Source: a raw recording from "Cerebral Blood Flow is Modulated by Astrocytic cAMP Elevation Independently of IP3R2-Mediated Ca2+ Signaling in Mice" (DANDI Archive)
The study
Astrocytes wrap the brain's blood vessels. The authors ask whether raising astrocytic cAMP changes vessel diameter, and whether this needs calcium release through the IP3 receptor type 2 (IP3R2). bPAC, a bacterial enzyme that makes cAMP under blue light, was expressed in mouse cortical astrocytes by AAV.

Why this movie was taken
It is one of many recordings, including other bPAC mice, controls and IP3R2 knockouts. Male mouse, 12 weeks, ketamine-xylazine anaesthesia; somatosensory cortex from above, one-photon macroscope (session label ROI3, LED1s). The file metadata names an Itpr2 mutant strain, the caption does not, so genotype is unsure. Albumin-mScarlet labels plasma, so surface vessels are bright; cAMP and calcium are not shown. Left: fluorescence. Right: smoothed change from the first 18 s, -5% black to +5% white. Bright lines along both walls mean widening, dark lines narrowing, one of each movement. Blue light 18.9-19.9 s; its leak can dim all vessels. Clip 0-119.2 s, 150 frames about 0.8 s apart, each averaging 4 raw frames (231-830 of 1600). Sideways shifts corrected and broad brightness changes divided out; bleaching may still brighten all vessels evenly. Scale not recorded.

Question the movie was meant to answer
Does the width of surface vessels change after the light pulse, and if so which vessels, when and in which direction?

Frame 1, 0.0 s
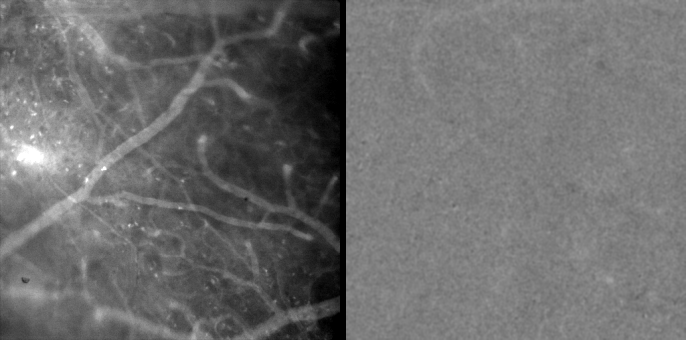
The cortical surface circulation is at rest here, before astrocytes receive any light. Albumin-mScarlet fills the plasma, outlining a long branching trunk, thinner side branches that fade where they probably dive into the cortex, and broader, blurrier vessels along one edge. Pial arteries feed penetrating arterioles and veins drain the tissue, but plasma label alone does not say which is which; the long, even-calibre trunk with its side branches could be an artery. The bright hazy patch with scattered puncta is probably albumin that has leaked or been taken up by perivascular cells, perhaps near an injection site.

Arteriolar width is set by smooth muscle tone, which in other work responds to neuronal, endothelial and astrocytic signals. Astrocyte endfeet wrap vessels inside the cortex and also approach surface arteries through the glia limitans. The pulse at 18.9 s should make bPAC raise astrocytic cAMP, testing whether this alone changes tone; if IP3R2 is missing, it also tests whether store calcium is needed.

For now the change map is nearly flat, with no paired lines along the trunk's walls, so calibre sits close to its baseline average. One faint pale arc near the upper vessels is too weak and isolated to call dilation.

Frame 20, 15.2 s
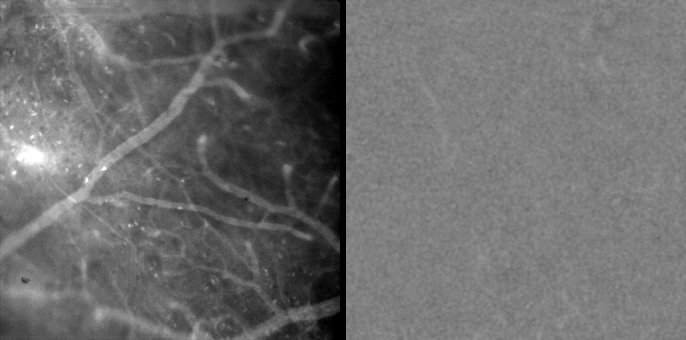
The arterial tree shows slow spontaneous vasomotion while bPAC is still unstimulated. The trunk, its long lower branch and the upper branches widen and narrow together by roughly 2%, widest near 4 and 12 s and narrowest near 6 and again at 10-14 s, so smooth muscle tone swings in step along the whole tree. In the change map this shows only as faint pale walls along the trunk at 3.2 s and faint dark ones at 6.4 and 9.6 s. The separate branching vessel and the broad lower vessels do not share the rhythm. In awake mice, pial arterioles oscillate at about 0.04-0.13 Hz while venules hardly change (PMC12096159), which supports reading the trunk as an artery and the others as probable veins. These swings set the size that any light response must exceed.

Small vessels flicker too. A tiny looped vessel beside the broad lower vessels dims briefly between about 5 and 10 s, then recovers, and a slim upper vessel now carries one pale streak. Red cells exclude labelled albumin, so passing changes in red-cell packing or flow probably explain both, although slight focus shifts could too. The earlier pale arc fits this reading: it later turned dark, then faded. None of this can be a response to cAMP induced by the pulse.

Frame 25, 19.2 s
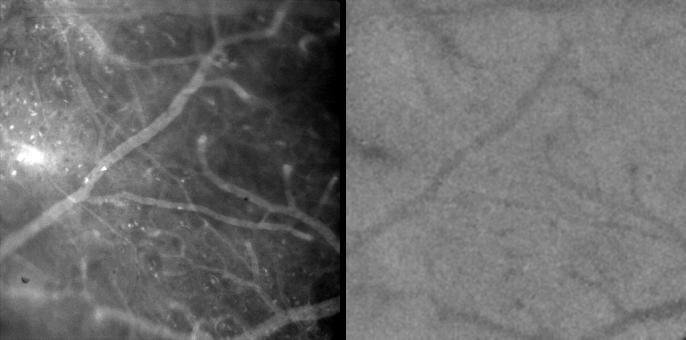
Blue light is now reaching the astrocytes, and bPAC has probably begun turning ATP into cAMP, though neither cAMP nor calcium is shown. The vessels have not visibly answered yet. Until 18.4 s, calibre stayed at baseline with no paired wall lines. The slim upper vessel's pale streak faded within a second or two, which fits passing red-cell packing better than a change in tone.

At 19.2 s the trunk, its branches and the broad lower vessels all darken in the change map, but across their whole width rather than along both walls, so this is not constriction. The hazy patch of probably extravascular albumin darkens too, which no change in smooth muscle tone would explain; leaked blue light lowering the contrast of everything bright does. A real response would need cAMP to build up, a signal to leave the astrocytes and smooth muscle to react, which probably takes seconds. The test is what remains at the walls once the light goes off.

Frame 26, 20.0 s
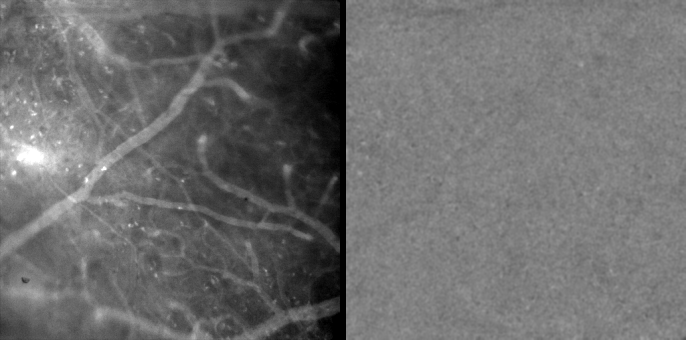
The vessels come out of the light pulse at their baseline calibre: with the blue light just off, the trunk, its branches and the broad lower vessels no longer stand out in the change map, and neither wall carries a bright or dark line. The whole-width darkening vanished within one 0.8 s step, together with that of the hazy patch. Plasma content or smooth muscle tone would hardly reset everywhere so abruptly, so this supports the light-leak reading and means that nothing vascular happened during the pulse that can be seen here.

The astrocytes' response should already be under way. In cultured neurons, a 50 ms flash on bPAC raised a cAMP-gated current that peaked about 1.2 s later and took another 10 s to fall by half (PMC8522238). If astrocytes behave similarly, cAMP is now near its peak or still climbing, and will stay raised in darkness until bPAC switches off and phosphodiesterases clear it. Any message to smooth muscle, with or without IP3R2-dependent calcium release, would have to follow. An unchanged calibre now therefore argues only against a subsecond response, not against a slower one.

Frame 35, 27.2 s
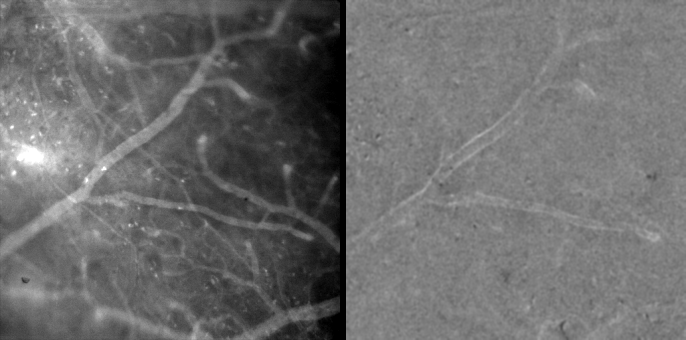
The trunk and the side branches it feeds are now dilating, about 6-7 s after the pulse began. The faint wall trace at 20.8 s was no larger than the earlier vasomotion, so it does not count as onset; by 25.6 s both walls of the middle trunk and the long lower branch brighten, and by 27.2 s the tree is about 6% wider, with lines reaching the upper branches, including a short one's tip. The segments start within about a second of each other, so relaxation is nearly simultaneous along the tree. Simple sideways movement would brighten one wall and darken the other; here both walls move outward, even in the lowest trunk segment, where one line is much fainter.

The separate branching vessel keeps its width and the broad lower vessel near the corner changes by only about 1%. This supports reading the trunk as an artery whose smooth muscle is relaxing, and the others probably as veins.

The delay would fit raised astrocytic cAMP acting through a slower relaxing signal, perhaps potassium, prostaglandins or adenosine. But blue light alone dilates surface arterioles and spares veins in naive mice under ketamine-xylazine (PMC5290324), so selectivity cannot exclude a direct light effect, and the uncertain genotype leaves IP3R2's role open.

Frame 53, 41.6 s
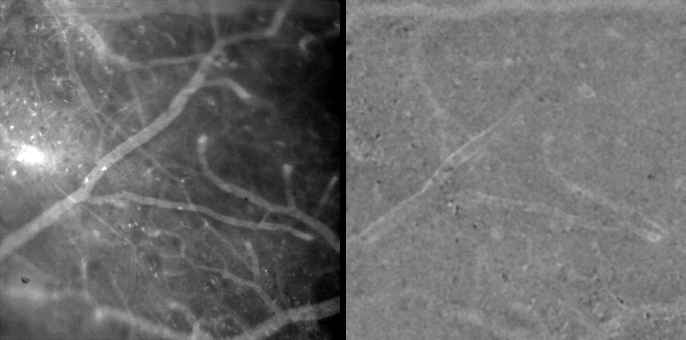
The arterial tree stays dilated throughout these 14 s, up to roughly 22 s after the pulse, so smooth muscle is held relaxed rather than twitching briefly. Widening reaches about 7% at 28 s, dips to about 3% near 30-31 s, recovers by 33 s and is greatest at 39.2 s, about 8-9% over the trunk and its branches together, when paired wall lines again reach the upper fork. By 41.6 s it has dropped to about 4%. Each dip appears in the trunk, the long lower branch and the upper branches at once, and swings at about the pace seen before the light, so vasomotion is probably riding on a sustained dilation.

A thin curved vessel that runs from the upper vessels to the middle trunk brightens along its length as the dilation begins, from about 28 s, and stays brighter. It is too slender to resolve two walls, so it may be widening or carrying more plasma; whether it joins the trunk or crosses it is unclear.

Astrocytic cAMP decaying slowly could sustain the dilation, although it was not measured. At 41.6 s the separate vessel, probably a vein, brightens for about one frame without widening, which points to plasma content or focus, not venous dilation.

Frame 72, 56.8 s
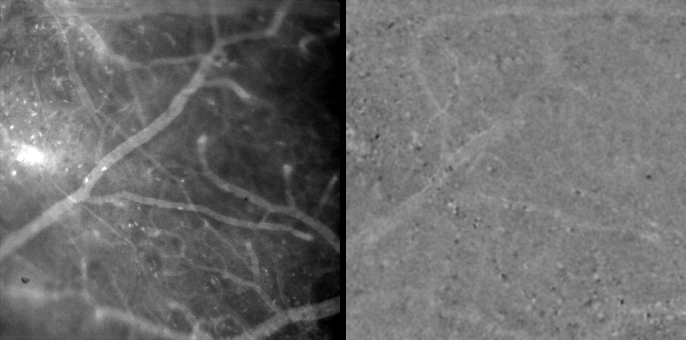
The trunk and its branches swing through two more cycles, then lose most of their widening about 35-38 s after the pulse. Calibre recovers to about 5% above baseline by 44-47 s, drops sharply to under 2% at 48.0 s, then climbs to about 7-8% at 52 s, when paired wall lines return to the upper fork and the short branch's tip. The fading at 41.6 s was therefore not recovery. By 53.6 s widening has halved again, and at 56.8 s only about 2% remains, with no dark lines: smooth muscle is regaining tone without constricting below baseline.

The swings are shared along the whole tree but not by the separate vessel, so they reflect smooth muscle tone rather than focus. Falling astrocytic cAMP could end the dilation, with vasomotion deciding exactly when the lines fade; another rebound is possible. The trunk also grows slightly brighter across its width while it narrows, so that band does not report calibre.

The separate vessel still shows no widening. The broad lower vessel near the corner is about 2% wider than before the light, with both walls slightly outward, a slow change that could be passive filling of a vein but is close to what can be resolved.

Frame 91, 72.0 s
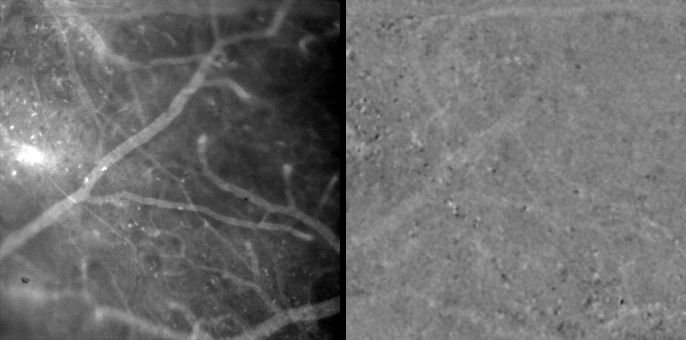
The arterial tree is returning towards baseline calibre, but not smoothly. It is almost back at 57.6-58.4 s, widens again to about 5% at 60-62 s, with paired wall lines along the middle trunk, long lower branch and short upper branch, and is back at baseline by 64.0 s. A weaker rebound of about 3-4% follows at 68-70 s along both the trunk and the long lower branch, and only about 1% is left at 72.0 s, about 53 s after the pulse. No dark lines appear, so there is no undershoot.

The peaks, roughly 7-9 s apart, come at about the pace of the swings seen before the light, and losing the lines within about 2.4 s is no faster than those swings were. This supports a waning dilation with vasomotion on top; astrocytic cAMP probably falls more steadily than the walls do, so it cannot explain each swing.

A thin vessel crossing the trunk is brighter between about 60 and 67 s, through one widening and the narrowing that follows. Its brightness does not track the trunk's calibre, so plasma content or focus explains it better than dilation. The separate vessel, probably a vein, still keeps its width.

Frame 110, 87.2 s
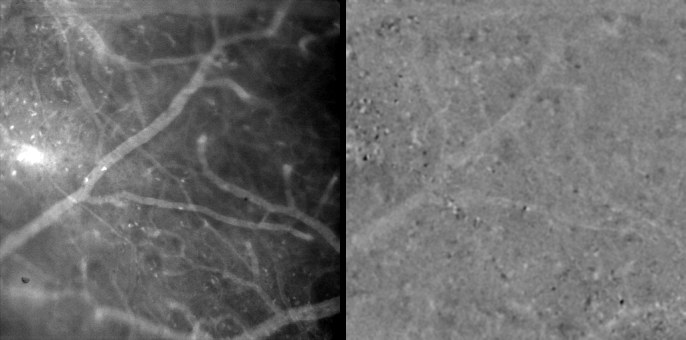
The arterial tree is back at its resting calibre, about 53-68 s after the pulse. Its width now moves within about 2% of baseline, a little wider near 80 and 87 s and a little narrower near 82 and 85 s, which is no more than the vasomotion seen before the light. No lasting dark wall lines appear, so smooth muscle has regained its tone without overshooting into constriction, and astrocytic cAMP is probably near baseline by now.

The trunk shows a pale band across its width, strongest in the lowest segment, but its walls sit where they were before the pulse, so this is not residual dilation. A control mouse given the same light shows vessels brightening across their width in the same gradual way without widening, so fading of the background is the likelier cause, with plasma content a smaller possibility.

The separate vessel, probably a vein, shows an intermittent faint line along part of its length but no change in width. The broad lower vessel near the corner remains about 2% wider than before the light; passive filling of a vein is possible, but so small a slow change could also come from drift.

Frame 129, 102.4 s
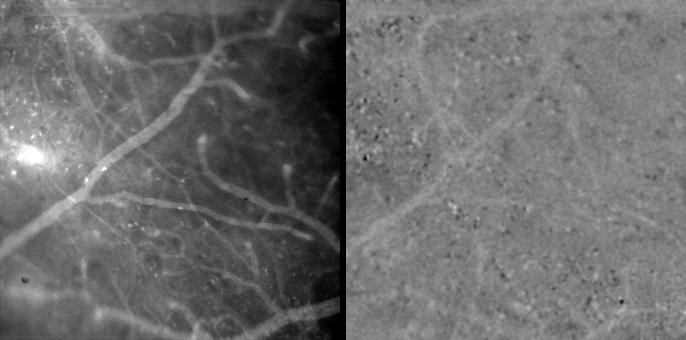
The arteries narrow below their resting calibre for the first time, about 73-77 s after the pulse, then recover. From 92 to 96 s the trunk, the long lower branch and the upper branches tighten together by about 2-3%, with both trunk walls moving inward; thin dark lines mark the far part of the long branch, the short upper branch at 94.4 s and the trunk at 95.2 s. This is somewhat deeper and longer than any narrowing before the light. By 97-98 s calibre is back at baseline, and a shorter dip of about 2% follows at 101-102 s. Smooth muscle is probably swinging between tone levels by vasomotion, now centred slightly on the narrow side; whether this is a delayed effect of the pulse cannot be told from one recording. The separate vessel does not share the narrowing, so focus or sideways movement is an unlikely cause.

The trunk keeps its pale whole-width band while its walls move in and out, so that band does not report calibre. The thin curved vessel near the upper vessels is no brighter than it has been since the dilation began; its lasting change is therefore not a late event, although plasma content, slight widening or background fading could all maintain it.

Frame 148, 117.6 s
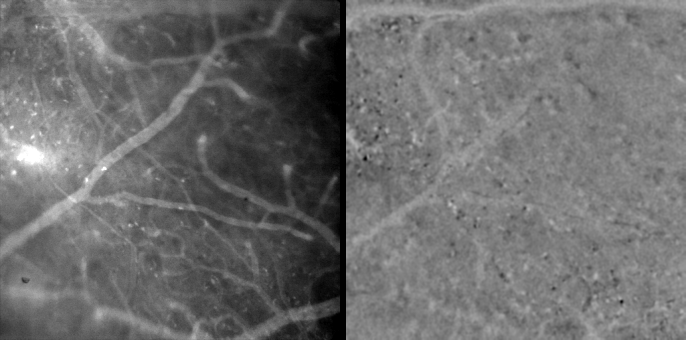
The arteries narrow clearly below baseline about 94-98 s after the pulse, then relax part of the way back. Calibre is within about 1% of baseline from 103 to 111 s, slightly wide at 107.2 s; by 112.8 s the tree is about 3-4% narrower and dark lines flank the middle trunk. At 115.2 s it is about 5% narrower, with dark lines also along the long lower branch and short upper branch, and at 117.6 s about 2% narrowing remains. This is deeper and more widespread than the narrowing near 92-96 s, and more than half the size of the largest dilation, so smooth muscle tightened across the whole tree for about 5 s.

Its lateness and brevity fit vasomotion better than a direct cAMP effect, although its depth exceeds the swings before the light. The separate vessel narrows by no more than 1-2% and the broad lower vessel drifts slightly below baseline, so sharper focus alone is an unlikely cause. The trunk's pale band persists while its walls move inward, again separating that band from calibre.

The thin, curved vessel brightens further around 107-109 s and is back by about 110 s to the slightly raised level it has kept since the dilation began, suggesting passing plasma content.

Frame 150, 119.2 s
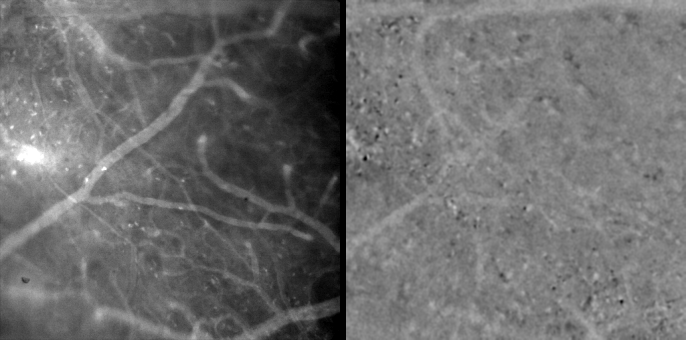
The arteries end the recording just below their resting calibre, about 100 s after the pulse. A thin dark trace still edges the middle trunk and the far part of the long lower branch at 118.4 s, but is almost gone along the trunk at 119.2 s, when the tree is about 1-2% narrower than before the light and only its lowest trunk segment stays about 4% narrower. Smooth muscle has given up most of the late narrowing, which supports vasomotion over a lasting constriction. The probable vein shows a faint, unpaired streak at 119.2 s, no larger than earlier flicker.

Over the whole movie, the tree swings by about 2% before the light, dilates from about 6-7 s after it, peaks at about 8-9% near 39 s on the clock, stays mostly wide until about 53 s, rebounds twice more weakly, returns to baseline by about 72 s, and then narrows briefly near 92-96 and 112-117 s. The separate vessel never widens; the broad lower one changes by about 2% at most. This timing fits relaxation driven by astrocytic cAMP. However, a single pulse, with neither cAMP nor calcium shown, cannot exclude a direct light effect or spontaneous vasomotion. The unsure genotype leaves IP3R2's role open.

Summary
Smooth muscle tone sets the calibre of surface arteries, and astrocytes may change it through signals released near vessel walls. Here blue light drives bPAC to make cAMP in astrocytes; labelled plasma shows only the vessels' response. Before the light, the trunk and its branches already swung together by about 2%, which is vasomotion. During the pulse (19.2 s) vessels and the hazy albumin patch dimmed together, then recovered by 20.0 s, which fits light leak rather than constriction. The trunk and its side branches then dilated almost together, exceeding the earlier swings by 25.6 s, about 6-7 s after light onset. Widening peaked at about 8-9% at 39.2 s, with dips near 30, 42 and 48 s, reached 7-8% again at 52 s and fell to about 2% by 57 s. Weaker rebounds followed at about 61 and 68-70 s. Calibre was back within the resting range by 72 s, then narrowed by about 3% at 92-96 s and 5% at 115.2 s, a change that had mostly reversed by 119.2 s. The delay and duration fit a response to raised astrocytic cAMP, although neither that nor the relaxing messenger was seen.

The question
Yes: the trunk, probably an artery, and its long lower and upper branches widen after the pulse. Paired wall lines appear by 25.6-27.2 s, widening peaks at 39.2 s and again at 52 s, and it is almost gone by 58 s before the rebounds. The separate branching vessel keeps its width; the broad lower vessel near the corner widens by only about 2%, slowly, which could be passive filling of a vein or drift. The late narrowings are brief and probably vasomotion. The movie answers which, when and which direction fairly clearly, but cause only partly. Blue light alone dilates surface arterioles and spares veins in naive mice under ketamine-xylazine (PMC5290324), so selectivity does not settle it. In a control mouse given the same pulse, the measured vessels stayed within about 1% on average, and arteries in two other bPAC mice (one given 3 s of light) widened by about 7-10%, which supports a bPAC effect, but the control vessels may be mostly veins. Uncertain genotype leaves IP3R2's role open, and no absolute diameters were measured.

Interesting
First, the dilation swings, with peaks near 28, 39, 52, 61 and 68 s. The same tree already swung at a similar pace before the light, near 0.1 Hz, while the separate vessel did not, so vasomotion probably rides on the response. The fast swings were only slightly larger during the dilation than before, so there is little sign that the pulse strengthened them. Confidence is fairly high for vasomotion, low for any strengthening. Minutes of baseline and repeated pulses, with diameter spectra, would test this.

Second, the late narrowings grow from about 3% at 92-96 s to 5% at 115.2 s, beyond any narrowing in the short baseline. They could be ordinary vasomotion, or tone overshooting after the dilation as the relaxing signal is withdrawn. Confidence in the narrowing is moderate to high, in its cause low. Longer recordings with and without light would separate these.

Third, a thin, curved vessel near the upper vessels brightens as the dilation begins, stays slightly brighter to the end, and brightens further only around 107-109 s. It does not follow the trunk's swings, so more plasma, fewer red cells or background fading could explain it as well as widening. Confidence is low to moderate; two-photon line scans of labelled red cells would test it.

